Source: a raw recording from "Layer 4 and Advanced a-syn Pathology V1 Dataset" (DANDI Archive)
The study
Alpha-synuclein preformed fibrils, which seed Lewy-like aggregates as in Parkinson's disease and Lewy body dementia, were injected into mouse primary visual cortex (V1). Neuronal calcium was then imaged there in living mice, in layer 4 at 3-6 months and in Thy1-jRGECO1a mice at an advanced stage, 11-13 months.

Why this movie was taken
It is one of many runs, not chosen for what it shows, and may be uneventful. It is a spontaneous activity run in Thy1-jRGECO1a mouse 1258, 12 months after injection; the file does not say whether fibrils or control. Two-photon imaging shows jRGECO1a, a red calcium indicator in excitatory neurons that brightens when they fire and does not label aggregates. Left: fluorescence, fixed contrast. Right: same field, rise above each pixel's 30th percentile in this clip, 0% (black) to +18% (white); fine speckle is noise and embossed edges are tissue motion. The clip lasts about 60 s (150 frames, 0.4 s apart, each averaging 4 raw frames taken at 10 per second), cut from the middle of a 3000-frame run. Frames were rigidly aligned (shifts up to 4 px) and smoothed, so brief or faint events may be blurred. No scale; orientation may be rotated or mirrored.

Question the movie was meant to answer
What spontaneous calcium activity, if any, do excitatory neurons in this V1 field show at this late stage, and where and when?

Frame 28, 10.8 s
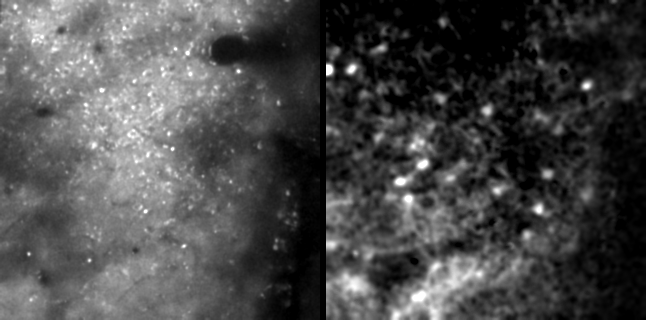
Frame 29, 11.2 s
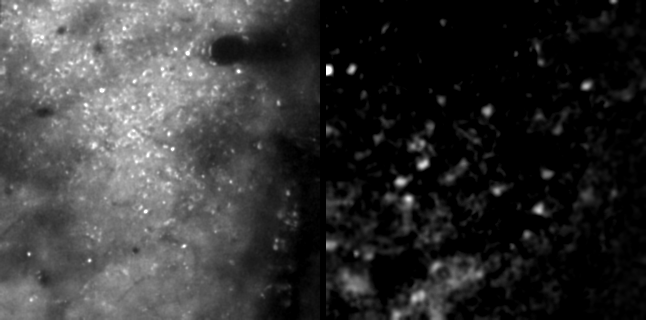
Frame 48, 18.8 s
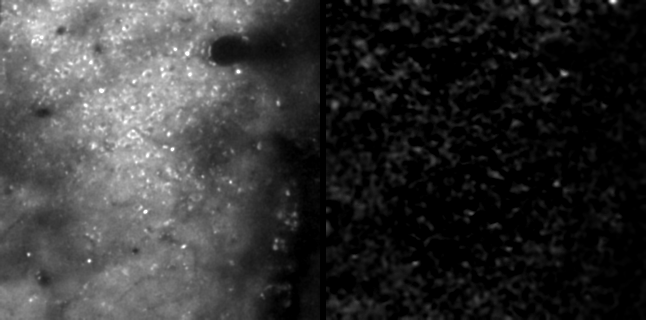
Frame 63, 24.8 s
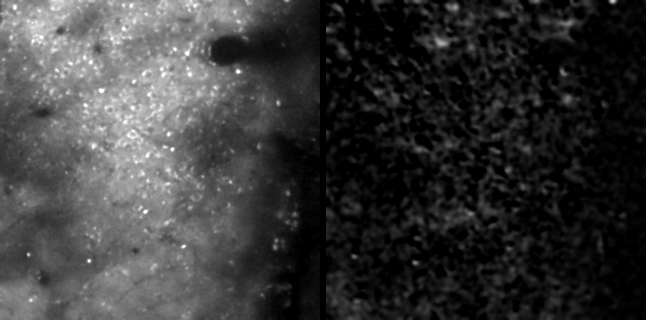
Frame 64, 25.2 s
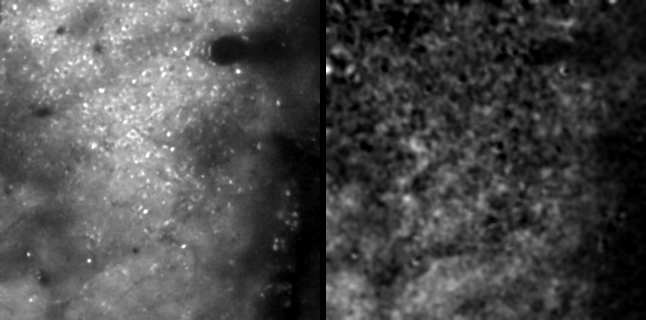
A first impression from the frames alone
Largely the same excitatory cells are recruited in three separate population events. Seen: the four-body mid-field layout, the paired bodies at the upper side margin and one body below the vessel return in the same places in all three events. The notes count 24-29 of about 46 bodies shared between any two events and 23 in all three, where chance would give one or two. The intervals are unequal, about 15 s and then 25 s, which argues against a fixed external rhythm. Known: stable co-active ensembles occur in mouse V1. Inference: a recurrent ensemble survives in this aged, injected hemisphere. Its membership looks graded, because the uppermost body of the group and a small lower one are weaker in the first event than in the third.

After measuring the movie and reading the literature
Overlapping cells light up in three brief bursts
In one minute of recording from an old mouse's visual cortex, three brief field-wide flashes lit up strongly overlapping sets of small bodies, probably nerve cells: 17 of 43 passed a strict test in all three flashes, and none of those 17 passed it at any other time.

Tests that could not be run come first. The full 10 Hz run, behaviour, a focus stack, LFP, injection group and matched fields were not available. Cause, mechanism, lasting stability and any effect of fibrils are therefore untested. The claim covers three events in one minute of one mouse.

Within that minute, the same bodies do return. The field brightens at 10.8, 25.6 and 50.8 s. After local neuropil is subtracted, the event maps correlate at 0.60 to 0.65, and no other frame matches an event above 0.10. Of 43 distinct bodies, 17 pass a strict threshold in all three events. When members are chosen on two events, 17 of 22, 17 of 21 and 17 of 18 pass in the third. Displaced maps share at most three bodies. When bodies are outlined without using the events, 12 of 419 pass in all three, where chance gives 0.07.

The overlap is strong but not complete: 26 of 43 fail the strict threshold in at least one event. Only 6 of the 17 core positions sit on an outlined bright body, so calling them cell bodies is an inference.

Motion is unlikely. Event shifts are a quarter pixel or less, and the clip's two motion episodes resemble each other but not the events. Against this, registration quality falls at events and recovers only partly when members are masked, and a small focus shift cannot be tested. The averaging and smoothing blur timing, but cannot copy a pattern between events 15 or 25 s apart.

Recruitment looks selective. None of the 17 core bodies exceeds z 5 outside events, and none of 32 bodies with transients of their own exceeds z 4 in an event. That these are separate populations remains unproven: the outlined-body test was not significant, and one of 12 outlined core bodies was active in a quiet frame.

Two of the reader's points weaken. The first event is weaker overall rather than clearly different in membership. The intervals are close to multiples of five seconds, so a rhythm is not excluded, although other five-second points show no clear rise. That an ensemble 'survives' pathology cannot be tested. No comparable pattern appeared in five other movies, but the test was insensitive.

An internal ensemble, an arousal or sensory response and a mild interictal-like discharge all remain possible triggers. The later dip may be optical or vascular.

The nearest published result is stable spontaneous ensembles in mouse V1 (PMC8376248). What is left is one further example of a known kind.

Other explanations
1. Tissue or focus motion (about 5%). Against: event shifts at most 0.25 px, uniform across bands; motion episodes match each other (0.30), not the events (-0.08 to 0.08); negative peaks at z>6 number 1, 2, 4 against 28, 34, 32 positive. For: registration quality falls at events and recovers only partly when members are masked (0.970, 0.968 to 0.979-0.980; median 0.986). No z-stack, so a focus shift is not directly testable.
2. Neuropil contamination (about 3%). Against: local subtraction leaves 0.16-0.55 for the named bodies. For: the field rises most in the lower part (7-12%) and most core positions are not on outlined bodies.
3. All neurons fire but only well-labelled ones show (about 7%). Against: 0 of 32 detectable solo bodies join.
Triggers, each compatible with the observation:
4. Arousal, movement or unrecorded sensory event (about 30%): no behaviour trace. Motion precedes event 1, but the second motion episode has no event.
5. Interictal-like discharge (about 15%). For: brief, stereotyped, field-wide. Against: small (3-8%), three per minute, 43 bodies among hundreds. No LFP.
6. Fixed rhythm: intervals of 14.8 and 25.2 s are near 3 and 5 times 5 s, so not excluded; but the field shows no clear rise at the other 5 s points (0.3% vs 0.1%, SD 0.9%).
The later dip (about -5%) is similar in dense, sparse and nearly dark areas: blood or another global gain change is as plausible as neuronal silence.

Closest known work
Nearest: PMC8376248 (opened, passages). Same: co-active groups in spontaneous activity of awake mouse V1, with stable membership (about half of ensembles stable, about 68% of their neurons kept). Differs: GCaMP6, L2/3, no synuclein study, weeks not one minute. Left as new: only one further example, with a red indicator in an aged mouse of a fibril study.
PMC6557841 (opened, passages): pyramidal cells range from weakly coupled soloists to strongly coupled choristers; a continuum.
PMC8643497 (opened, passages): striatal fibrils raise S1 spontaneous activity and pairwise correlation during whisking, not when stationary.
PMC5604087 (opened, passages): interictal-like events in some GCaMP6 lines, 0.1-0.5 Hz; 0/2 in GP4.3 Thy1-GCaMP6s.
PMC6181368 (opened, passages): Thy1-jRGECO1a line and kinetics.

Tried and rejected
Motion, neuropil only, chance overlap, visibility alone.
Not established: separation of event and solo cells (p 0.14, 0.20) and their different positions (p 0.09, 0.11).
Matching this field to other runs of mouse 1258 failed: peaks no higher than for another mouse.
Not possible here: firing order, the full 3000-frame 10 Hz run, following cells across sessions, fibril versus control.
Own error: the first detrend zeroed frames 1 and 150 and allowed duplicate bodies, inflating the core from 17 to 23; redone in a check.
Processing: a temporal 1-2-1 filter spreads each event over neighbouring frames and could create apparent gradual onset, but cannot link frames 37 or 63 apart. The shared per-pixel baseline could favour noisy pixels, but other frames use the same baseline and do not match (0.10). The right panel was not used for counts. The excerpt is 600 of 3000 raw frames, so event rate and persistence over the run are unknown.

